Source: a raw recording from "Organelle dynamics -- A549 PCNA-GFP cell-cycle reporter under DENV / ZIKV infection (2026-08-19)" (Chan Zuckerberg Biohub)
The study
Live A549 human lung adenocarcinoma cells, endogenously tagged with PCNA-GFP, were left uninfected (well B2) or infected with dengue (B3) or Zika virus (B4), MOI 5, 70,000 cells seeded per well, and imaged in 3D on the mantis label-free and light-sheet microscope. There are 25 fields per condition; fields of one well can overlap, so they are not independent replicates.

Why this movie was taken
It is one dengue field from a collection made to follow a cell-cycle reporter and label-free cell appearance during infection; it was not chosen for what it shows. Left: PCNA-GFP fluorescence in white, which reports DNA replication foci in S phase. Right: label-free phase of the same field, one plane. No channel shows which cells are infected. There are 67 frames, 30 min apart, from 5 h to 38 h after infection, so virus was added before filming; 0.227 µm per pixel. Fluorescence is a projection that may not span the full cell depth, shown at gamma 0.55 with fixed contrast; the brightest parts can saturate. Bleaching, drift and focus are uncorrected.

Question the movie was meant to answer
How, if at all, do PCNA signal, cell-cycle behaviour and cell appearance change over time in a dengue-exposed culture, compared with uninfected and Zika-exposed fields?

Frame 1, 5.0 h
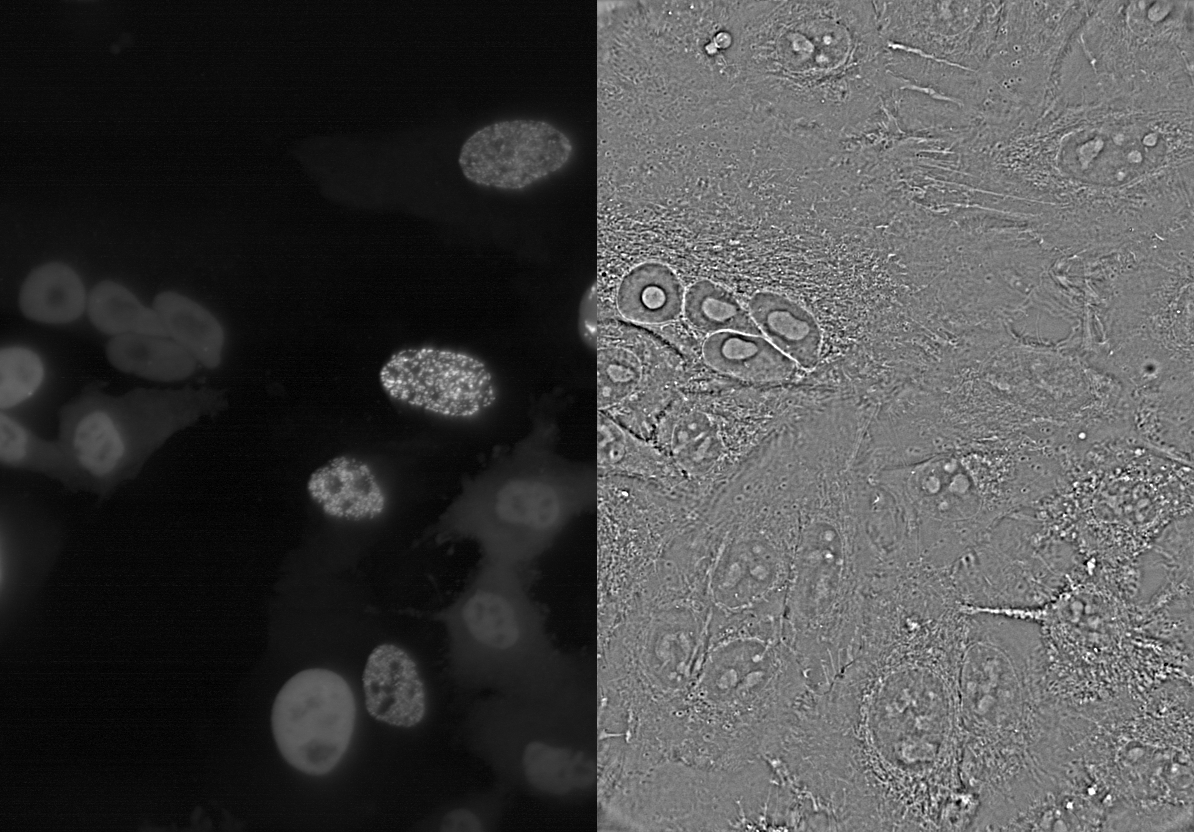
These A549 cells carry GFP on their own PCNA, the ring-shaped clamp that holds DNA polymerase on its template. In S phase the clamps gather at replication sites as foci; outside S phase PCNA spreads through the nucleoplasm. Early S usually shows many fine foci, and later S fewer, larger ones as heterochromatin is copied. Dengue is a positive-strand RNA virus that replicates on cytoplasmic ER membranes, so any effect on this nuclear cycle would be indirect. The movie can test whether cells keep entering S and dividing, and whether their appearance changes.

At 5 h the culture is asynchronous and several cells are replicating DNA. Four whole nuclei are filled with PCNA foci around dark nucleoli, with the coarsest, brightest foci in the central one, probably further into S. The large, smooth, bright nucleus near the bottom may be in G2, while dim nuclei with cytoplasmic signal are probably in G1 or resting; one frame cannot settle this.

Label-free phase shows mostly flat, spread cells, some with granular cytoplasm. A tight group of four sharply outlined nuclei, each with one prominent nucleolus and diffuse PCNA, stands out; they may be crowded cells or share one cytoplasm. Nothing here identifies infected cells, and this early, virus is probably only entering or beginning translation.

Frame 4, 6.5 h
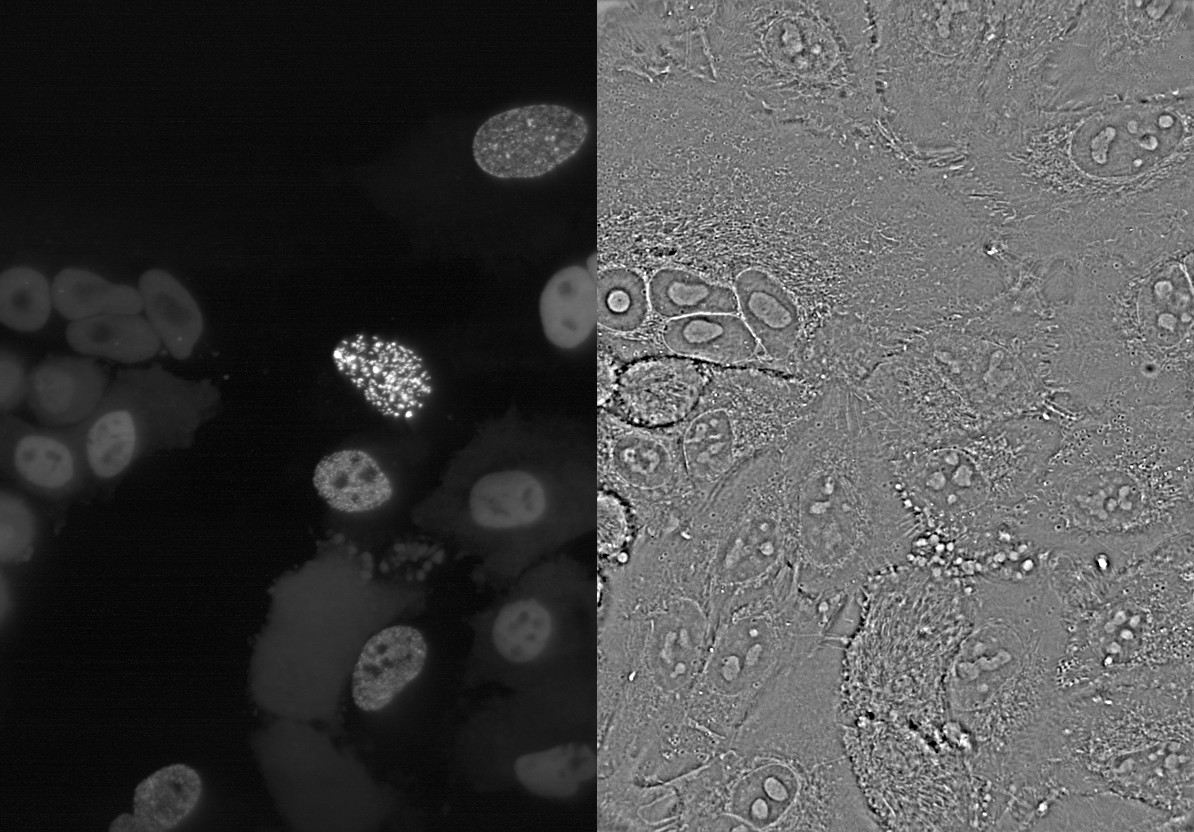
The large smooth nucleus was indeed in G2: its cell enters mitosis and divides within this interval. By 5.5 h PCNA has spilled from the nucleus through the whole cell, as expected once the nuclear envelope breaks down. The cell is rounded at 6.0 h and forms two adjoining, flattening bodies by 6.5 h. PCNA is still dispersed in both, so nuclear re-import is not yet evident. Small blebs filled with PCNA fringe the upper daughter; such cortical blebbing is common as cells re-spread and need not mean death. Beside the four-nucleus group, another bright nucleus gives way to a rounded cell with diffuse PCNA, probably a second mitosis.

The central nucleus advances through S phase, its foci becoming fewer, larger and brighter, consistent with a move toward heterochromatin replication. The other focus-filled nuclei keep finer patterns and are still replicating. So replication and division both continue at 6.5 h, although infection of these particular cells is unknown.

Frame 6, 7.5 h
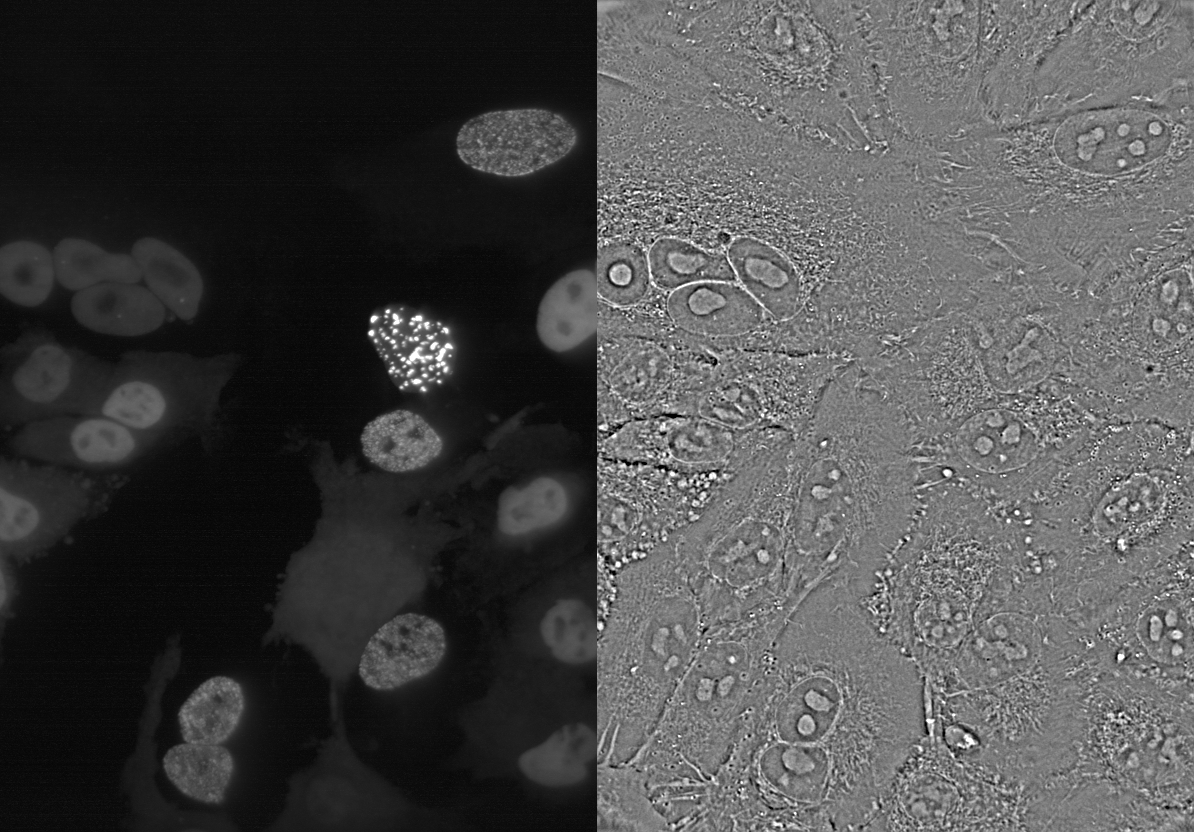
The daughters of the lower division are leaving mitosis. Their blebs retract as irregular lamellae spread, and by 7.5 h they have drawn apart with a thin strand between them, probably the cytokinetic bridge awaiting abscission. Label-free phase now shows a rebuilt nucleus with nucleoli in the upper daughter, yet PCNA is still spread through its cytoplasm with little nuclear enrichment. Nuclear assembly therefore precedes obvious PCNA accumulation here, perhaps because import is still recovering. Beside the four-nucleus group, the post-mitotic cell has flattened and regained modest nuclear PCNA by 7.0 h, consistent with mitotic exit; its sister was probably the body lying against it at 6.5 h. The cell flattening further down the left edge is not that sister: it was already round at 6.0 h, so it is a separate mitosis.

The central nucleus moves deeper into late S, its PCNA gathered into fewer, larger clusters. Two touching nuclei that have moved up from the lower edge carry similar fine foci, so they are replicating together, either in one binucleate cell or in closely paired cells. No virus-specific change is evident.

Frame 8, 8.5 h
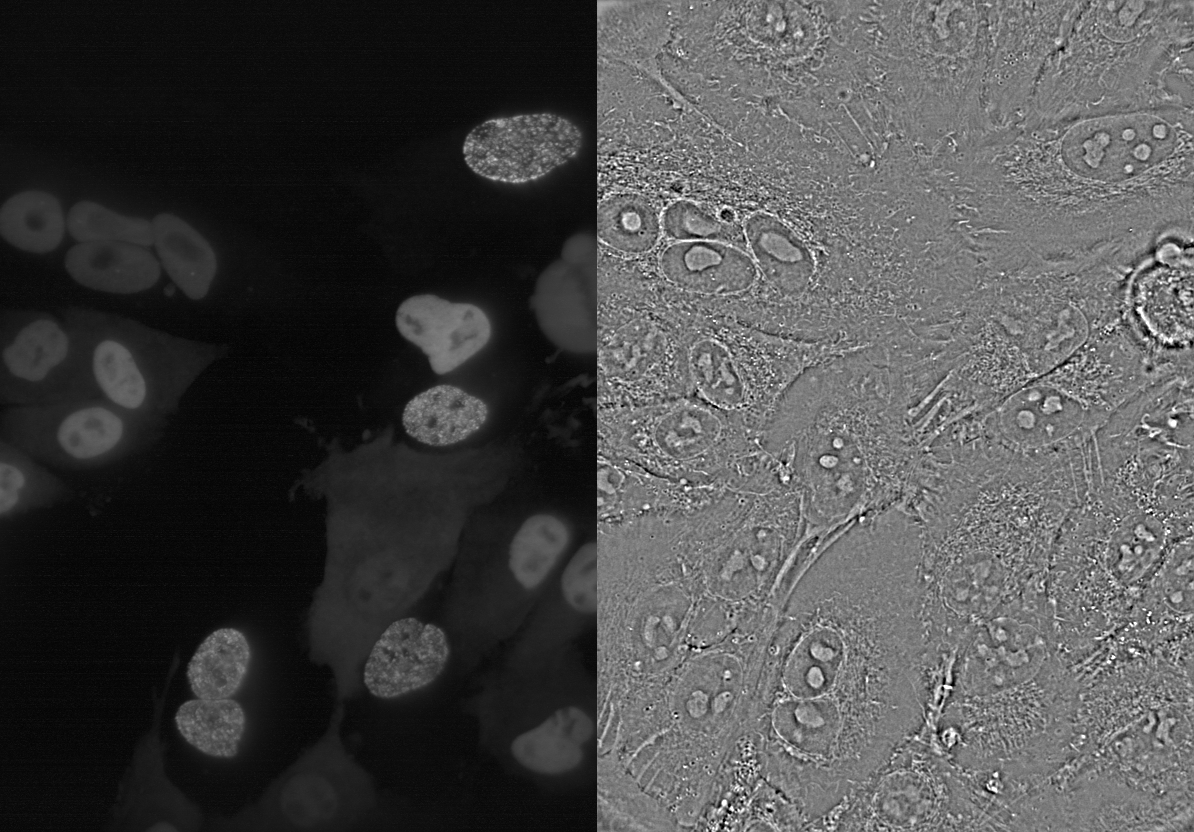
The central cell finishes copying its DNA and passes from S phase into G2. At 7.5 h its PCNA was locked in large, bright late-S clusters; by 8.0 h only a few small foci remain in an otherwise even nucleus, and by 8.5 h these too are gone, leaving smooth PCNA around dark nucleoli. The clamps have probably been unloaded as the last heterochromatin was completed, returning PCNA to the soluble nuclear pool. Loss of foci with nuclear PCNA retained fits this better than nuclear breakdown.

At the right edge, another cell with smooth nuclear PCNA rounds up by 8.0 h and its PCNA spreads through the cell, consistent with mitotic entry; division is not yet visible. The upper daughter of the lower division now shows a faint PCNA-enriched nucleus, so import is slowly recovering or its PCNA is low in early G1. The uppermost nucleus gains brighter foci, many at its periphery, suggesting progression toward mid-S. The cycle thus continues in these cells.

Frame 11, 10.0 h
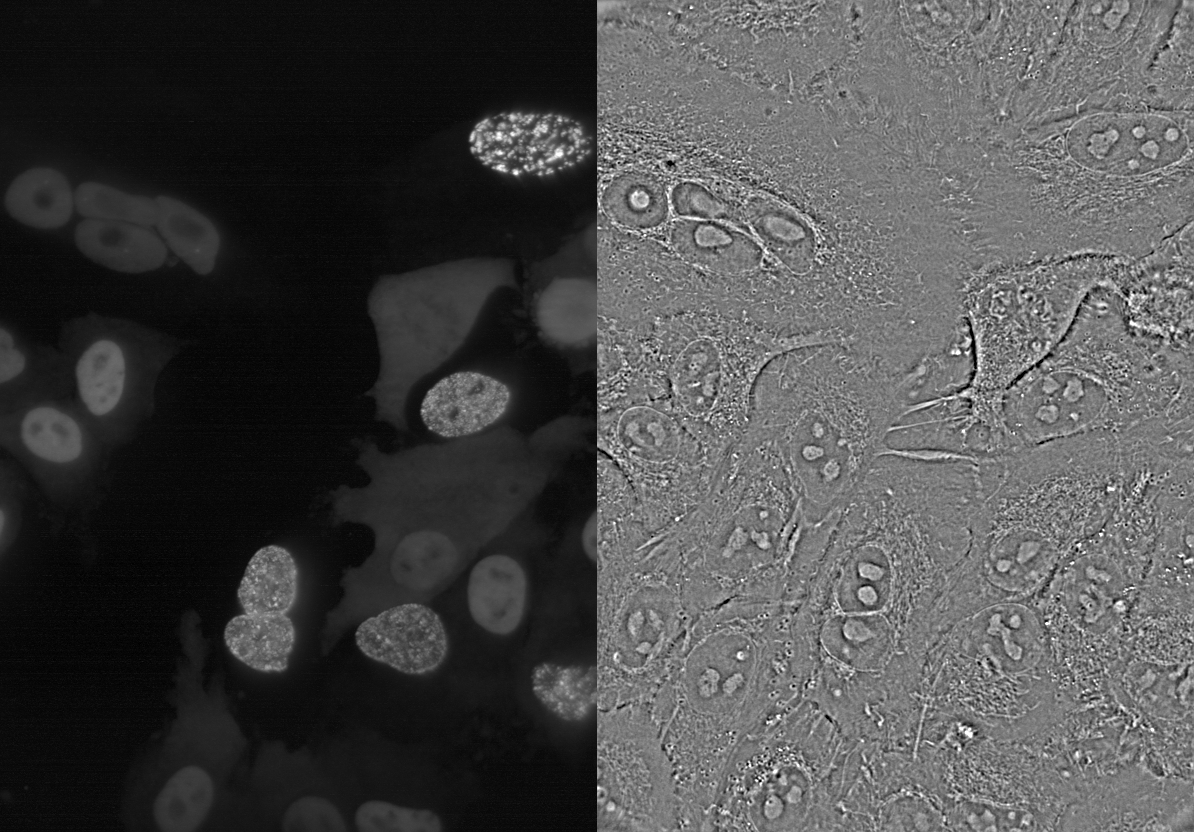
The cell that finished S phase by 8.5 h now probably enters mitosis. PCNA stays confined to its smooth, lobed nucleus through 9.5 h, then fills the whole cell by 10.0 h, while phase shows steep, retracting edges with trailing fibres and no clear nuclear outline. Envelope breakdown explains this best, though rounding is incomplete and division is not yet seen. If so, its G2 lasted only about 1.5–2 h, with no sign of a G2 block in this cell.

The uppermost nucleus moves on toward late S: its foci become coarser and brighter, especially after 9.0 h, probably as heterochromatin replicates. The nucleus below the mitotic cell, the touching pair and the lower one keep finer foci.

The upper daughter's nucleus becomes steadily more PCNA-enriched, consistent with early G1 recovery. A coarse-foci nucleus at the lower right replaces a smooth one too abruptly to call S-phase entry; it may be another cell.

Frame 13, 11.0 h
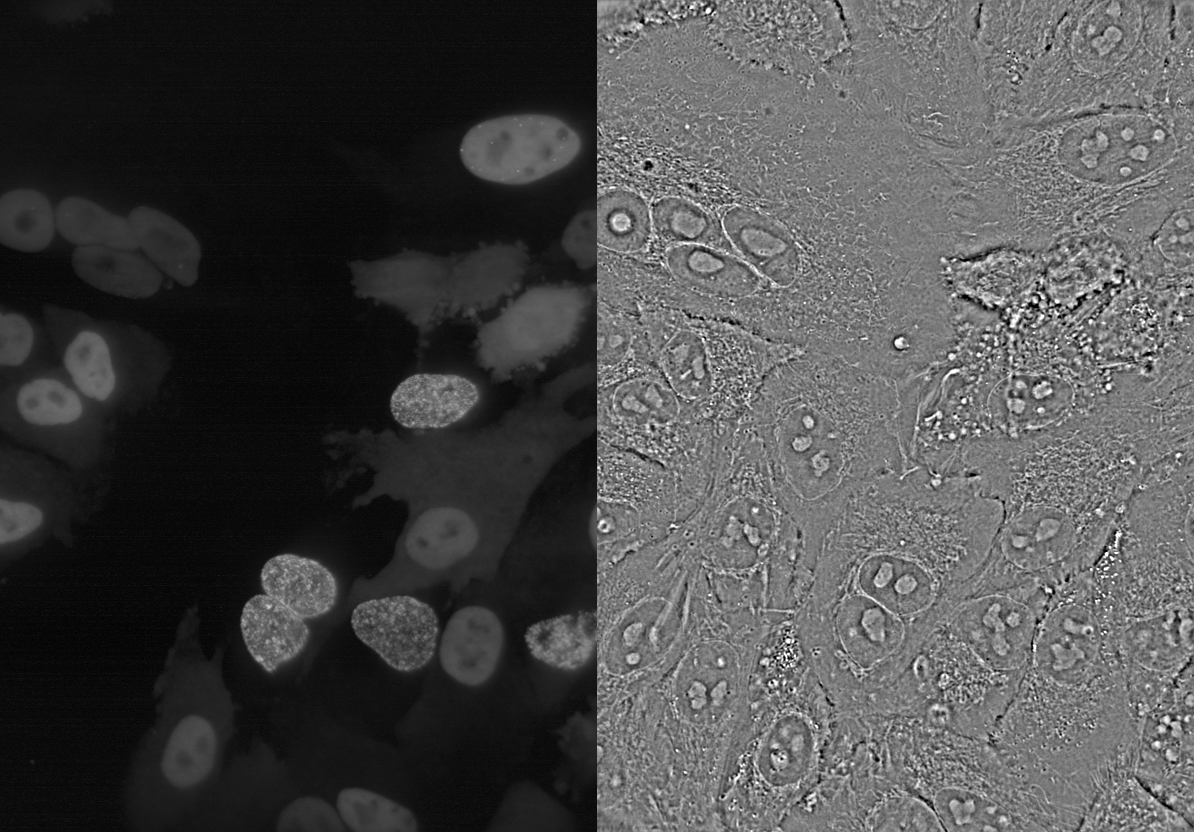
The central cell is confirmed in mitosis and divides. PCNA fills its body at 10.0 h; by 10.5 h the cell has rounded and is pinched into two lobes, and by 11.0 h two blebbing bodies are re-spreading, with PCNA still diffuse. Envelope breakdown to cleavage therefore took no more than about an hour, and the short-G2 estimate holds. The neighbouring mitotic cell at the right edge is also flattening behind a blebbed margin, with PCNA slightly stronger centrally, consistent with mitotic exit; its sister cannot be identified securely.

The uppermost cell finishes S phase. Its PCNA gathers into fewer, larger late-S clusters at 10.5 h, then is smooth by 11.0 h apart from a few tiny puncta, so most clamps unloaded within 30 min as it entered G2.

The touching pair still share a fine pattern, and the earlier upper daughter keeps gaining nuclear PCNA. In phase, bright granules now cluster around the S-phase nucleus below the dividing cell, whose foci persist; their identity, and any link to dengue, is unknown.

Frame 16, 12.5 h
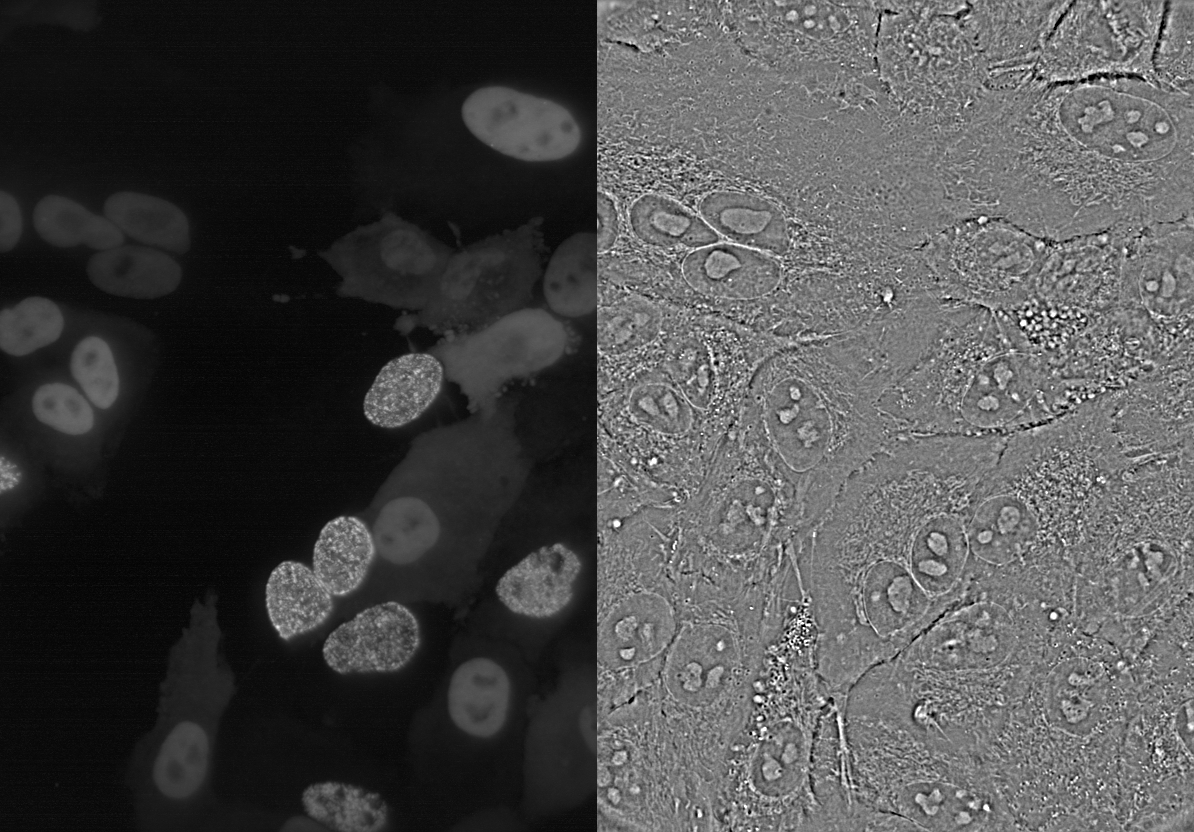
The central daughters enter G1 and rebuild their nuclei. They flatten by 11.5 h, and by 12.0 h both phase and PCNA show faint nuclei, which sharpen by 12.5 h while much PCNA stays cytoplasmic. The neighbouring post-mitotic cell, which rounded at 8.0 h, does not follow: it spreads and loses its blebs, but its PCNA stays bright and nearly even, slightly weaker at the centre, and phase shows no clear nucleus in it.

Two cells probably enter S phase. A nucleus at the lower edge and another at the left edge are smooth through 11.5 h, then hold bright, patchy foci by 12.0 h, as clamps load onto newly firing origins. This makes S-phase entry more plausible for the lower-right nucleus I had hesitated over; its foci are now finer and more even.

The uppermost nucleus loses its last puncta by 12.0 h and stays in G2. The touching pair keep matching fine foci, and their neighbours also continue replicating. Scattered granules near the central S-phase nucleus give way to a compact cluster of round bodies, perhaps vesicles or lipid droplets; nothing ties them to dengue.

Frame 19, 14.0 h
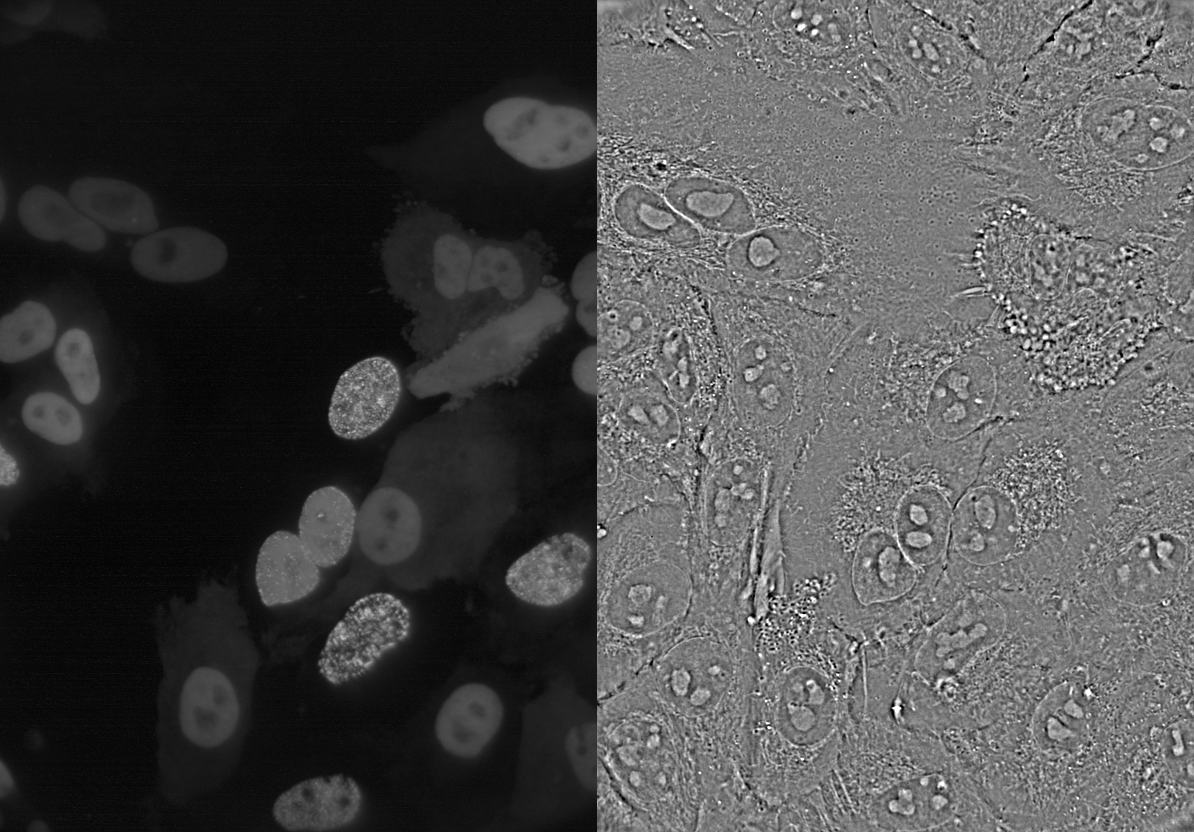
The touching pair finish S phase together. Both nuclei are full of bright foci at 13.0 h; by 13.5 h these thin to scattered puncta over a rising diffuse pool, and by 14.0 h the nuclei are almost smooth, as clamps unload and the cells, or one cell, approach G2. This synchrony down to the exit favours a shared cytoplasm, since nuclei in one cell usually receive the same cell-cycle signals, but tightly paired sisters remain possible.

Their replicating neighbours run behind. The nucleus above coarsens its foci, while the one below resolves into sharper, brighter clusters, many peripheral, suggesting mid-to-late S. The right-hand nucleus keeps a finer, patchy pattern.

The central daughters' nuclei become clearer as G1 proceeds. The slower post-mitotic neighbour instead narrows and still shows no clear PCNA-enriched nucleus, perhaps from delayed import or abnormal exit. The uppermost cell remains in G2 after about 3 h, longer than the central cell did; its nucleus is now indented. Neither delay can be tied to dengue.

